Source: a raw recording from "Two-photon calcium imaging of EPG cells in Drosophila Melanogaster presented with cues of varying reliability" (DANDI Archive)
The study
EPG neurons are head-direction (compass) cells of the Drosophila central complex. Their axons tile the protocerebral bridge, a row of glomeruli in which each half maps the full circle of directions. The authors ask how cue reliability shapes the head-direction signal and how cues are combined and learned.

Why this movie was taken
One of many recordings with a stripe, wind or both. A head-fixed adult female (60D05/GCaMP7f) walks on a ball; a bright stripe, the only direction cue, moves with her own turns (closed loop), before a block pairing stripe and wind. GCaMP7f brightens with calcium. The bridge runs across the frame. Top: fluorescence, mean of 12 planes, so depth is lost. Bottom: rise above each pixel's 20th percentile in this clip; leftover brain movement also shows there. 183 frames over 59.49 s, about 0.33 s apart, each averaging 3 volumes; motion-corrected in plane, smoothed, fixed contrast; possibly mirrored; scale not recorded. The stripe is not visible. Ball heading (cumulative degrees, sampled every 1.5 s) stays between -114 and 76, with no full turn: 67 at 9 s, 19 at 10.5 s, -31 at 31.5 s, -114 at 33 s, 13 at 34.5 s, 63 at 43.5-46.5 s, 76 at 55.5 s, 41 at 58.5 s.

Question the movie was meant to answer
Where along the bridge is calcium raised, and does this change over time in relation to the fly's heading?

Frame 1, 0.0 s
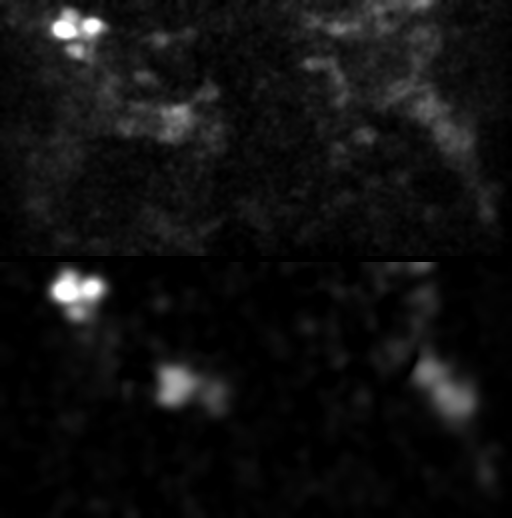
The EPG neurons hold the fly's sense of direction. From other work, each receives input in one wedge of the ellipsoid body and sends an axon to a glomerulus of the protocerebral bridge. Local excitation and broad inhibition confine firing to one bump on the ring, which turning signals shift and visual input anchors to landmarks. Because each half of the bridge maps the full circle, one bump should appear there twice, both copies moving the same way along the row. GCaMP7f reports the calcium that accompanies this firing, smoothed over a fraction of a second. The experiment asks whether the bump follows heading when the stripe is the only direction cue, before wind is paired with it.

Right now the compass appears to hold a single direction. Calcium is raised in one patch in each half, nearer the midline in one and farther out along the opposite arm, with most of the bridge between them near baseline. That asymmetry fits two repeated maps rather than mirror images. The compact, very bright cluster beyond the bridge is probably cell bodies, perhaps of active EPG neurons, and should not be read as a third bump. One frame cannot show which heading this pattern represents, or whether it tracks turns.

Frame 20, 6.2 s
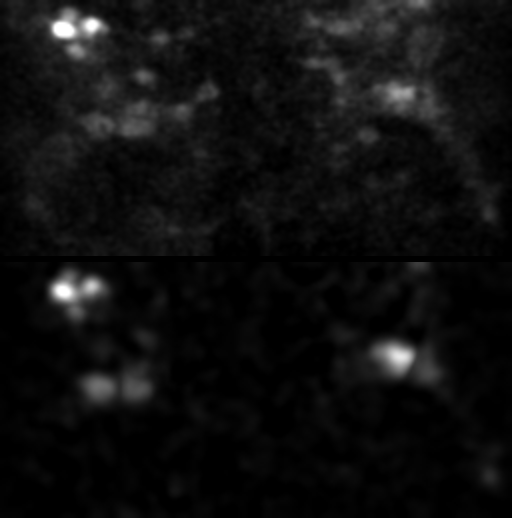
The compass bump has shifted, and its two copies moved together. For about five seconds the EPG population kept returning to nearly the same direction, but between 2.0 and 4.6 s both halves rocked together by up to about one glomerulus, while heading samples stayed at 13-15 degrees. Brief turns between samples, or wandering of the bump itself, could explain that. Between 5.2 and 6.2 s, calcium fell in the glomeruli that had led and rose in their neighbours: away from the midline in one half, toward it in the other. That is the same direction along the row, as expected if both halves repeat one map, and the step is about one glomerulus so far. The surrounding anatomy stayed in place, so brain movement is an unlikely explanation.

Heading rose from 15 to 55 degrees between 4.5 and 6.0 s, so a turn probably drove the step, with turning signals and the moving stripe pushing excitation to adjacent EPG neurons while inhibition silenced those left behind. This is the first sign of tracking. The bright cluster dimmed slightly as the bump left, strengthening the guess that it includes EPG cell bodies.

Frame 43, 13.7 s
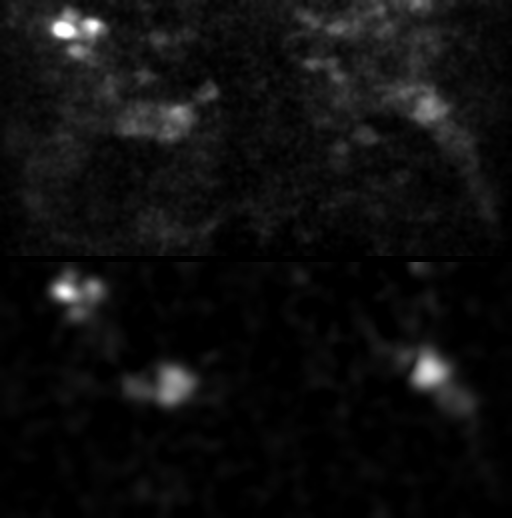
The compass has now reversed together with a measured turn. The bump first finished its earlier move by 6.5 s, by about one glomerulus, and the EPG neurons held that direction until 9.8 s, while heading stayed at 67-69 degrees. By 10.5 s both copies had stepped back past their 6.2 s positions, toward the midline in the half nearer the bright cluster and outward in the other.

Ball heading fell from 67 to 19 degrees between 9 and 10.5 s and then stayed at 15-27, so direction and timing support tracking. The bump moved roughly 65-70 degrees at about 45 per glomerulus, more than the sampled 48. Turning signals and the moving stripe probably acted together, and this cannot separate them.

While heading was nearly constant the bump weakened: from 11 to 13 s its peaks fell by about half and weak calcium spread to the high-heading flank, before it strengthened again by 13.7 s. In other flies EPG bump amplitude varies with turning speed (PMC5440168), so reduced turning is a possible cause.

The cluster fell to its baseline during the hold and rose again with the reversal, consistent with cell bodies of direction-tuned EPG neurons.

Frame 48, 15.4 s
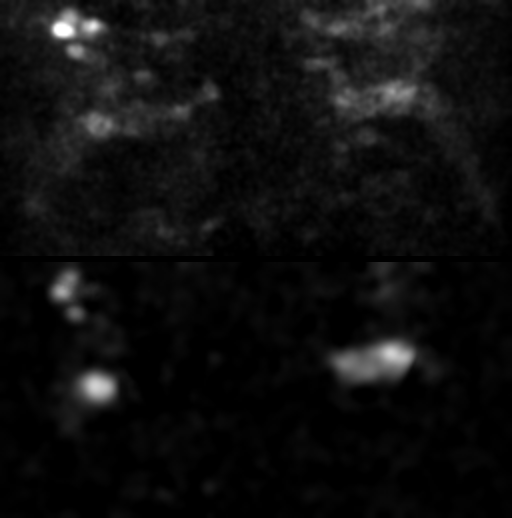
The compass has swung back the other way, and the bump gets there by passing through neighbouring glomeruli instead of jumping. The EPG neurons held near their previous direction until about 14.1 s. By 14.4 s calcium had risen in the adjacent glomeruli, away from the midline in the half nearer the bright cluster and toward it in the other. Old and new neighbours shared the signal briefly, then the old ones faded to baseline by 15.4 s. Overlap is expected of excitation spreading locally while inhibition silences the trailing edge, though GCaMP7f decay also prolongs it.

The step is about one and a half to two glomeruli in one second, roughly 70-90 degrees. Heading rose from 15 to 71 degrees between 13.5 and 15.0 s, so a fast turn in the expected direction accompanied it, and the bump again moved somewhat farther than the sampled heading. One copy ends compact and the other spans two glomeruli, perhaps because the two halves' maps are known to be offset by half a wedge spacing of the bridge, 22.5 degrees (PMC9477501).

Cells in the cluster dimmed unequally, as expected of EPG cell bodies with different preferred directions.

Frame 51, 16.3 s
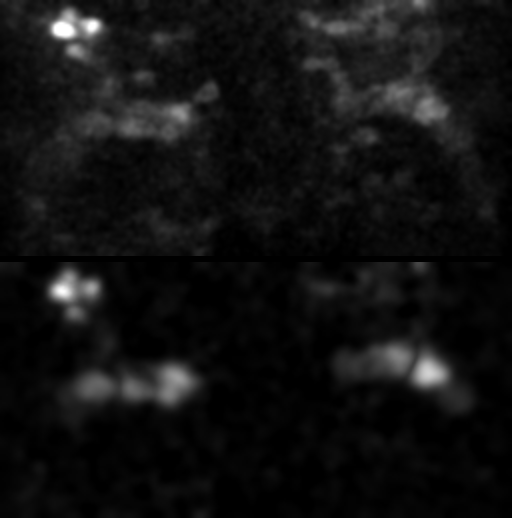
The compass has reversed again, in its fastest step so far. The EPG neurons held their direction until 16.0 s, leaning slightly farther outward in the half nearer the bright cluster. Within one frame, calcium then rose toward the midline in that half and outward in the other, so both copies moved together and an uneven brain shift is unlikely. The leading peaks lie about one and a half to two glomeruli away, although with the lingering signal the population as a whole has shifted by only 50-60 degrees.

The fly probably made a quick, saccade-like turn back: heading was 71 degrees at 15.0 s and 35 at 16.5 s, the fall that the earlier measured turn predicts for this direction.

Old, intermediate and new glomeruli are raised together in the half nearer the cluster. The old signal is probably mostly GCaMP7f decay plus averaging of three volumes, so this frame cannot separate a fast sweep from a jump. Two cells in the cluster brightened with this reversal, as in the last shift this way, supporting direction-tuned EPG cell bodies.

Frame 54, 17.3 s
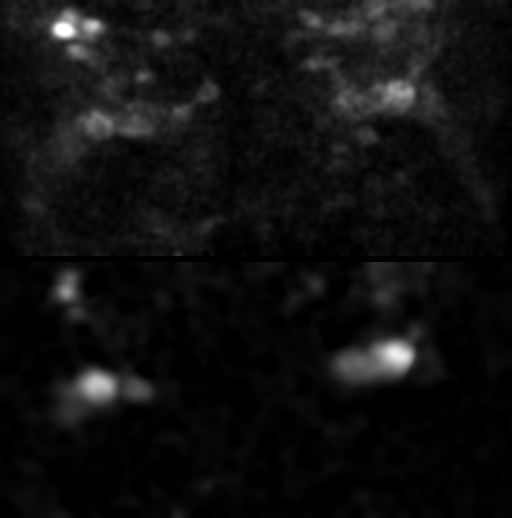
The compass has undone its last shift: the EPG bump held the new direction for only about two frames, then returned close to where it was before 16.3 s. At 16.7 s the old outer glomerulus in the half nearer the cluster was still fading, which supports calcium decay there rather than a second bump. By 17.0 s calcium had risen again in that glomerulus and toward the midline in the opposite half. By 17.3 s the trailing glomeruli were near baseline, so inhibition had probably silenced them as GCaMP7f cleared.

The return spans about two glomeruli in one half and one to one and a half in the other. The middle glomerulus never became the brightest, so a fast sweep and a jump remain indistinguishable. Heading samples of 71, 35 and 61 degrees at 15.0, 16.5 and 18.0 s follow the same out-and-back course, so a quick pair of real turns is a better explanation than an internal slip of the network.

The cluster peaked at 16.7 s and dimmed after the bump left, perhaps because calcium clears more slowly from EPG cell bodies.

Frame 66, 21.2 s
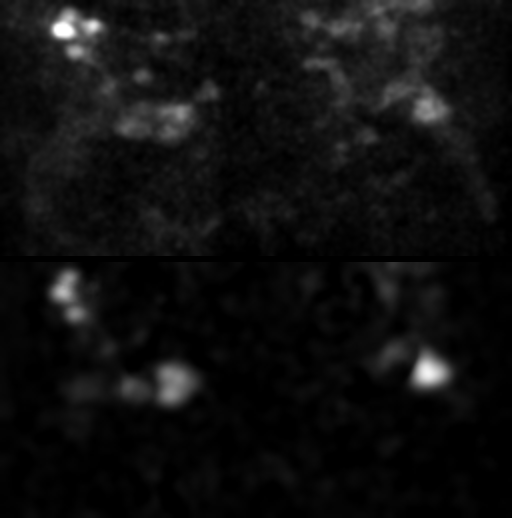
The compass held nearly one direction for more than three seconds, then stepped again the way it did at 10.5 and 16.3 s. Until 20.6 s the EPG bump only leaned back and forth, by less than a glomerulus. Both halves leaned together, so these are movements of the bump itself. The lean from 19.6 s, toward the midline in the half nearer the cluster, matches a small fall in heading from 61 to 51 degrees between 18.0 and 19.5 s.

Between 20.6 and 21.2 s, calcium rose toward the midline in the half nearer the cluster and outward in the other. The peaks moved about two glomeruli and one, roughly 45-90 degrees, as heading fell from 51 degrees at 19.5 s to 30 at 21.0 s, the expected direction. The former peaks are now faint, so inhibition has probably silenced those EPG neurons while GCaMP7f clears.

The broader copy is now in the half nearer the cluster, as a half-glomerulus offset between the two maps could produce, though calcium decay may contribute. The cluster dimmed during the hold and brightened with the step, again consistent with direction-tuned EPG cell bodies.

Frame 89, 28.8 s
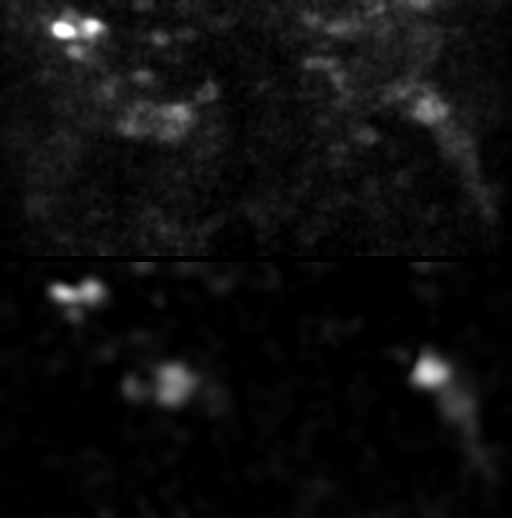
The compass swung both ways, then settled for about four seconds. By 22.6 s the EPG bump had undone its last step, moving about two glomeruli away from the midline in the half nearer the cluster and toward it in the other. By 23.9 s it had reversed past its 21.2 s position, recruiting the next glomerulus toward the midline and the outer arm opposite. By 24.8 s it had come partway back.

Heading took the same course: 30 degrees at 21.0 s, 49 at 22.5 s, -18 at 24.0 s and 21 at 25.5 s. It then stayed at 15-24 degrees to 28.5 s while the bump stayed put, so local excitation and inhibition, with the stripe, are probably sustaining one direction. During this hold bridge calcium faded by nearly half up to 28.1 s and partly recovered at 28.8 s, again while the fly's heading changed little.

The bump now sits roughly half a glomerulus lower along the heading axis than at 21.2 s, in line with 15 rather than 30 degrees. The cluster includes a cell not raised at 21.2 s; if these are EPG cell bodies, its preferred direction may lie near this lower heading, though slow calcium history could contribute.

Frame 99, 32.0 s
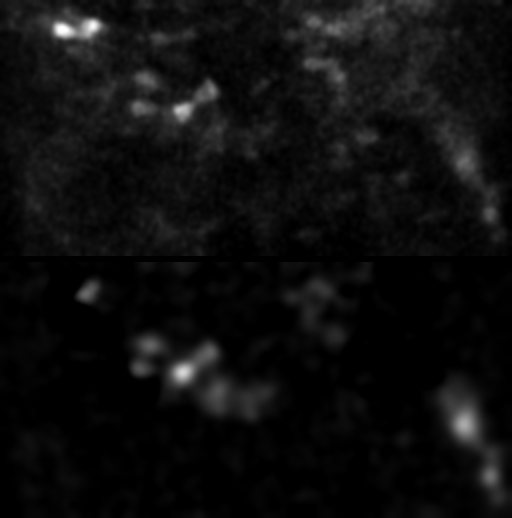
The compass is drifting rather than jumping: over about three seconds the EPG bump slid along the row, toward the midline in the half nearer the cluster and outward in the other. The outer copy moved about one glomerulus by 30.1 s, then handed over to the next one out from 30.4 s, which led alone by 32.0 s. In the cluster half faint calcium meanwhile reached one glomerulus farther toward the midline. A slow shift like this lets excitation spread to neighbouring EPG neurons as inhibition removes the trailing edge.

Heading fell from 15 degrees at 28.5 s to -29 at 30.0 s, a 44-degree fall beside a bump shift of about 35. It was still -31 at 31.5 s, so the later movement, about 15 degrees, reflects either turning between or after the samples or a bump that drifted slightly beyond the sampled heading.

The brightest compact spots beside the inner copy are probably not the bump. They sharpened from 30.4 s where faint spots already stood, so they may be EPG cell bodies or fibres overlapping the bridge in projection; a depth shift could also contribute. The cluster cells faded unequally, as expected if they prefer the direction being left.

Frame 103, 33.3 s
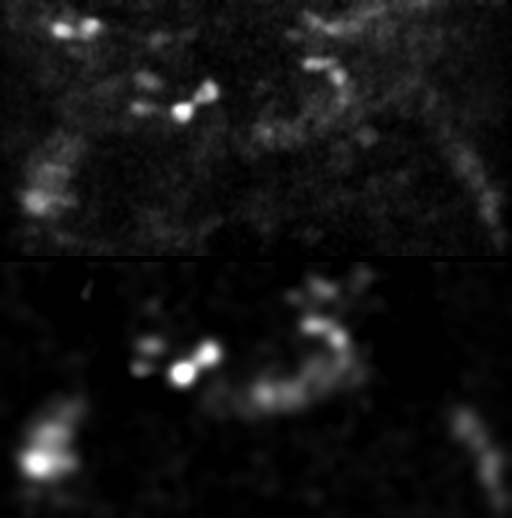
The compass has swept round to the end of its map and re-entered at the other. The EPG bump nearly held until 32.7 s. By 33.0 s calcium appeared at the outermost tip of the half nearer the cluster, and by 33.3 s it spread inward along that arm. The other copy's outer arm faded, its remaining signal shifted outward, while the middle signal moved to and across the midline. Because each half maps a full circle, this is one continuous rotation, not a third bump; all three patches coexist partly because GCaMP7f is still decaying.

Heading fell from -31 to -114 degrees between 31.5 and 33 s. The direction and rough size, about two glomeruli, fit the earlier prediction and strengthen tracking, with calcium probably lagging the turn slightly.

The compact spots beside the inner copy stayed put but brightened from 32.7 s, as did a curved strand on the opposite side. These are probably EPG cell bodies or fibres tuned to this direction; fixed positions argue against movement.

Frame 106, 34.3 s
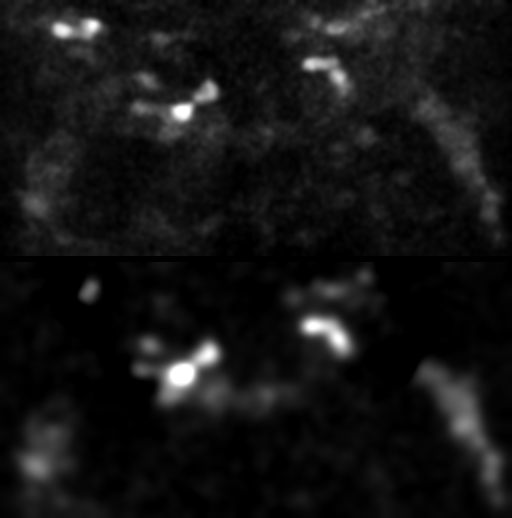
The compass has turned back the way it came, carrying its bump across the ends of both maps again. The EPG neurons held the wrapped position through 33.7 s. By 34.0 s calcium was rising again in the outer arm of the half farther from the cluster, and the central signal was spreading back across the midline. By 34.3 s that arm was raised well inward and a new patch stood beneath the compact spots, while the tip of the half nearer the cluster and the far side of the midline had faded. Local excitation probably recruited the new glomeruli while inhibition silenced the old ones, whose residue is mostly GCaMP7f decay.

Heading rose from -114 to 13 degrees between 33 and 34.5 s. The reversed direction fits, and a shift of roughly two to three glomeruli is plausible for 127 degrees, with the turn perhaps unfinished.

The curved strand stayed bright after the bump left, so calcium probably clears slowly there and its brightness is weak evidence for direction tuning.

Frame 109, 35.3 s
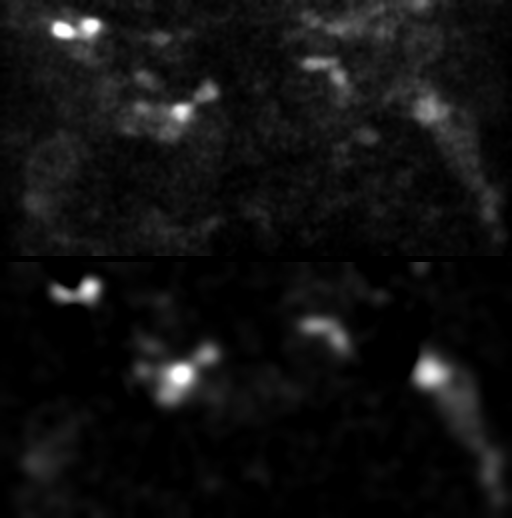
The compass has finished its return: the EPG bump moved about one more glomerulus in the same direction, then settled. By 34.6 s calcium had concentrated at the inner end of the arm farther from the cluster, while the rest of that arm faded through 35.3 s. In the other half, the patch beneath the compact spots persisted and faint signal spread away from the midline, as the midline and outer tip cleared. One copy is now compact and the other dimmer, with the spots masking part of it.

Because the shift came mostly within one frame of the 13-degree sample, it could reflect either a turn still finishing or calcium catching up. The new peak then held while the old signal decayed, as expected if local excitation sustains the bump and inhibition keeps the trailing EPG neurons quiet.

The curved strand and compact spots dimmed gradually, supporting slow calcium clearance. Two cluster cells brightened, as they did near 19 degrees, consistent with direction-tuned EPG cell bodies.

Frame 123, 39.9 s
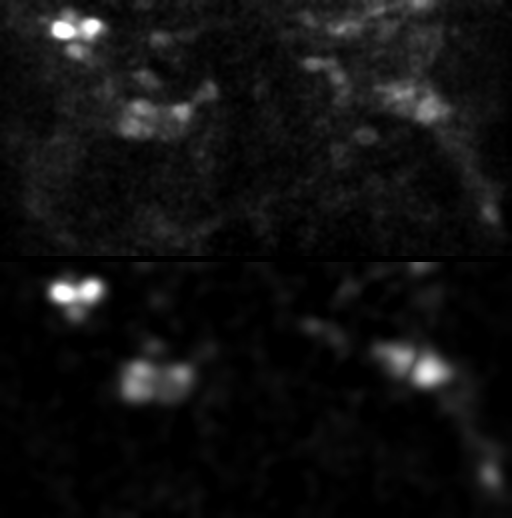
The EPG compass held its direction for about a second and a half, then rocked both ways and ended up to about one glomerulus further along. Until 36.9 s the bump barely moved. By 37.6 s calcium had spread away from the midline in the half nearer the cluster and toward it in the other. By 38.2 s this was reversing, and by 38.6 s both copies had passed their starting positions the opposite way, where they stayed until 39.2 s. A quick step of about one glomerulus or slightly more then brought them back by 39.9 s.

The copies moved together each time, so turning signals probably shifted one shared bump. Heading samples match each swing in direction: 11 degrees at 36.0 s, 30 at 37.5 s, -8 at 39.0 s and 14 at 40.5 s. The swings are therefore most likely real turns, followed by the compass.

Both copies now span neighbouring glomeruli, as expected of a bump between wedges or of lingering GCaMP7f signal. A third cluster cell came and went with these swings, so some probable EPG cell bodies follow the bump faster than I suggested.

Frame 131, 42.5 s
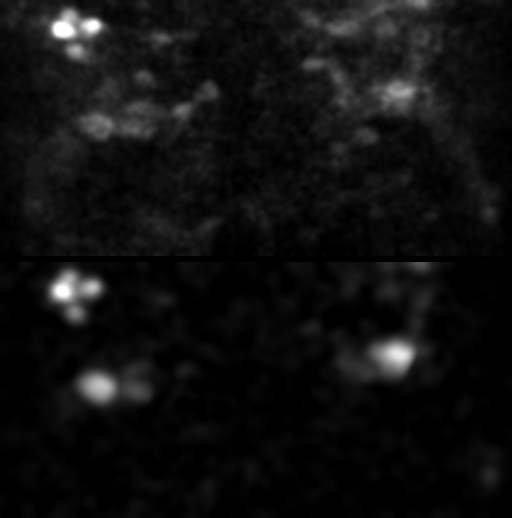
The EPG compass first leaned back slightly, then stepped to a new direction, carrying both copies of the bump together. From 39.9 to 40.9 s, calcium drew into the glomerulus nearer the midline in the half by the cluster and into the outer one opposite, a shift of under one glomerulus. From 41.2 s the high-heading neighbours began to refill, first in the cluster half and by 41.5 s opposite. By 42.2 s the peaks had moved about two glomeruli outward in the cluster half and one inward opposite. The trailing glomeruli faded by 42.5 s, probably reflecting inhibition plus GCaMP7f clearance.

Heading rose from 14 degrees at 40.5 s to 59 at 42.0 s, bracketing the step and agreeing with its direction. The bump moved roughly 60-65 degrees from its 40.9 s position, more than the 45 sampled, as in the earlier turns. If heading stays near 63 until 46.5 s, the bump should hold.

In the cluster, one cell brightened while its neighbour dimmed, as expected of EPG cell bodies with different preferred directions.

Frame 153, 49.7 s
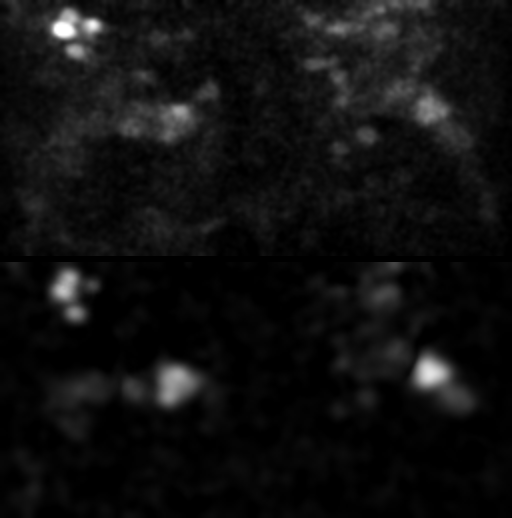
The EPG compass held its direction while heading stayed near 63 degrees, then turned back. From 42.5 to 47.4 s both peaks kept their glomeruli, as predicted, so recurrent excitation and the stripe probably stabilised the bump together. Calcium slowly strengthened on the flank farther out in the half nearer the cluster and farther in opposite, while the peaks dimmed by about a third until 46.7 s. This lean, under one glomerulus, began while the heading samples were equal, so it could be slight network drift or a small turn between samples.

At 48.4 s the neighbours on the other flank were recruited, but by 49.0 s they had faded and the old peaks had strengthened: a brief lean that was undone. The main step followed, through a frame at 49.4 s in which old, intermediate and new glomeruli were all raised. By 49.7 s the peaks had moved about two glomeruli toward the midline in the cluster half and one outward opposite. Heading fell from 63 degrees at 46.5 s to 49 at 48.0 s and 5 at 49.5 s, the expected direction.

The cluster faded over about three seconds after the bump arrived and rebrightened with the reversal, consistent with direction-tuned EPG cell bodies whose calcium clears slowly.

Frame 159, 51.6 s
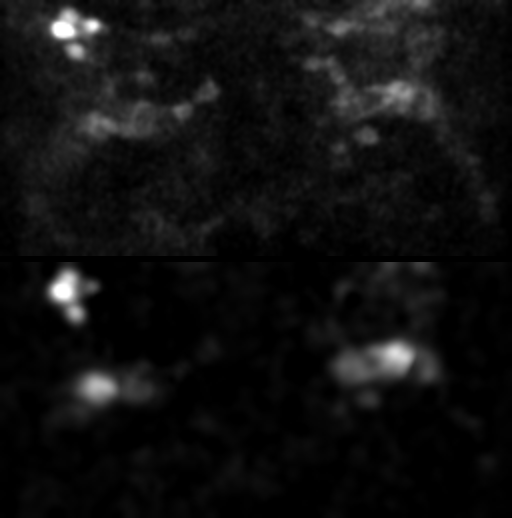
The EPG compass has reversed again, and this time its bump visibly travels through intermediate glomeruli. Until 50.0 s both peaks held, with faint signal still one glomerulus farther out in the half opposite the cluster; that flank cleared by 50.3 s as the peak began to lean back. Calcium then grew in the neighbour away from the midline in the cluster half and, by 50.7 s, toward it opposite. In the cluster half that neighbour was the brightest from 50.7 s, before the peak reached the next glomerulus at 51.6 s. Such a sequence is expected of excitation handed between adjacent EPG neurons while inhibition removes the trailing edge, and it argues against a jump here.

The shift began slowly and quickened in the last frame, totalling about two glomeruli in the cluster half and one to one and a half opposite. Heading rose from 5 degrees at 49.5 s to 42 at 51.0 s, matching the direction and the slow phase; the fast finish came after that sample, so the fly probably turned on.

One cluster cell brightened by 50.0 s and dimmed from 51.3 s while its neighbours stayed bright, as expected of EPG cell bodies with different preferred directions.

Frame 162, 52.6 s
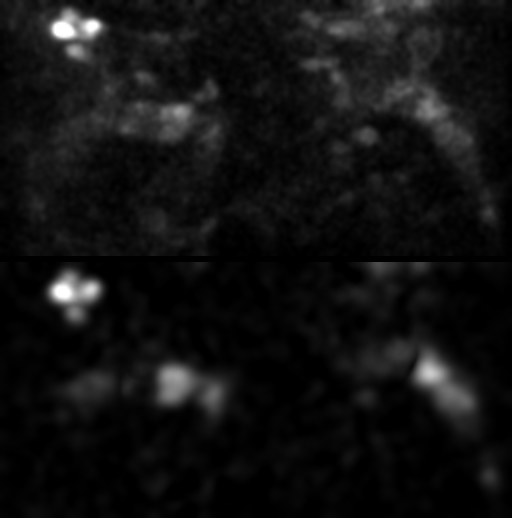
The EPG compass finished its outward swing and then abruptly reversed. At 52.0 s calcium was still advancing away from the midline in the half nearer the cluster and toward it opposite, so the turn of the last note had not quite ended. By 52.3 s the bump was being rebuilt on its other flank, toward the midline in the cluster half and along the outer arm opposite. By 52.6 s the new peaks dominated and the old ones had nearly faded, as expected if inhibition silenced those EPG neurons while GCaMP7f cleared.

The shift is about two glomeruli in each half, roughly 90 degrees, with weaker signal one glomerulus beyond. In the cluster half the intermediate glomerulus stayed dimmer than either end at 52.3 s, so a fast sweep and a jump cannot be separated here, unlike the previous, slower shift.

Heading was 42 degrees at 51.0 s and -1 at 52.5 s, so a quick turn lowered it in the expected direction; the peak between those samples was not recorded, so the turn may have been larger than 43 degrees. If tracking holds, the bump must return before heading reaches 76 at 55.5 s. One cluster cell brightened with the reversal, consistent with a direction-tuned EPG cell body.

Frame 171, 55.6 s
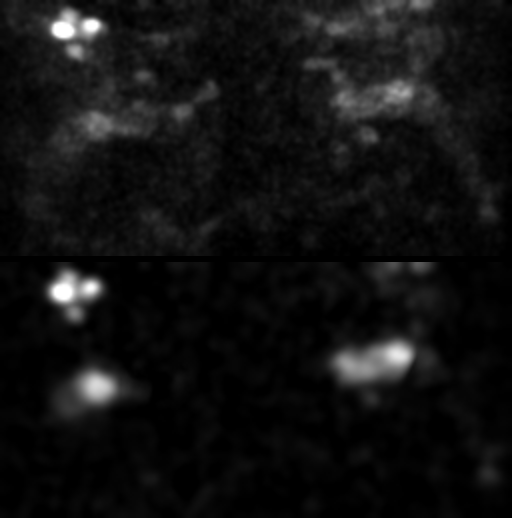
The EPG compass rocked around its new direction for about two seconds, then swung back the way the last note required. After 53.0 s the bump drew away from the midline in the half nearer the cluster and toward it in the other. By 53.9 s the next glomerulus along was raised in both halves. The bump fell back by 54.6 s and leaned out again at 54.9 s. Shared wobbles of about one glomerulus are probably small turns; heading had risen from -1 degrees at 52.5 s to 32 at 54.0 s, matching the first of them, though network noise may contribute to the rest.

By 55.6 s the peaks had moved about two glomeruli outward in the cluster half and one to two inward opposite, and the old glomeruli were near baseline, probably through inhibition and GCaMP7f clearance. Heading is 76 degrees at 55.5 s, so the bump reached the high-heading side on time, strengthening tracking. Over the whole swing from 53.0 s the bump moved about 90 degrees for 77 of heading.

The cluster stayed bright, with one cell slightly dimmer, consistent with EPG cell bodies trailing the bump. If heading falls to 41 by 58.5 s, the bump should end about one glomerulus back.

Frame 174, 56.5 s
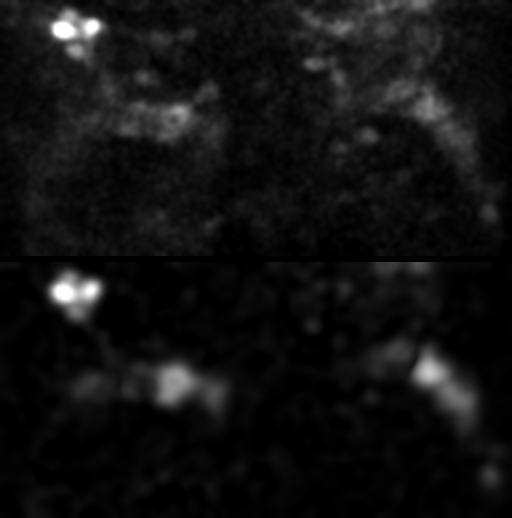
The EPG compass held its high-heading direction until 55.9 s, then swung back toward the midline in the half nearer the cluster and outward in the other. At 56.2 s the old, intermediate and new glomeruli of the cluster half were all raised, while in the opposite half the trailing glomerulus dimmed first and the outer arm was recruited. By 56.5 s the new peaks dominated, about two glomeruli along in both halves. The intermediate glomerulus was near baseline beforehand and rose only in passing, so GCaMP7f decay cannot explain it; this favours a fast sweep through neighbours, although each frame averages three volumes.

Heading fell from 76 degrees at 55.5 s to 20 at 57.0 s, the predicted direction and a larger turn than the later value of 41 alone implied. Roughly 90 degrees of bump movement still exceeds the 56 sampled. Either the fly turned farther between the samples, or the bump moves with a gain above one, as several earlier turns also suggest.

The cluster barely changed, consistent with EPG cell bodies trailing the bump.

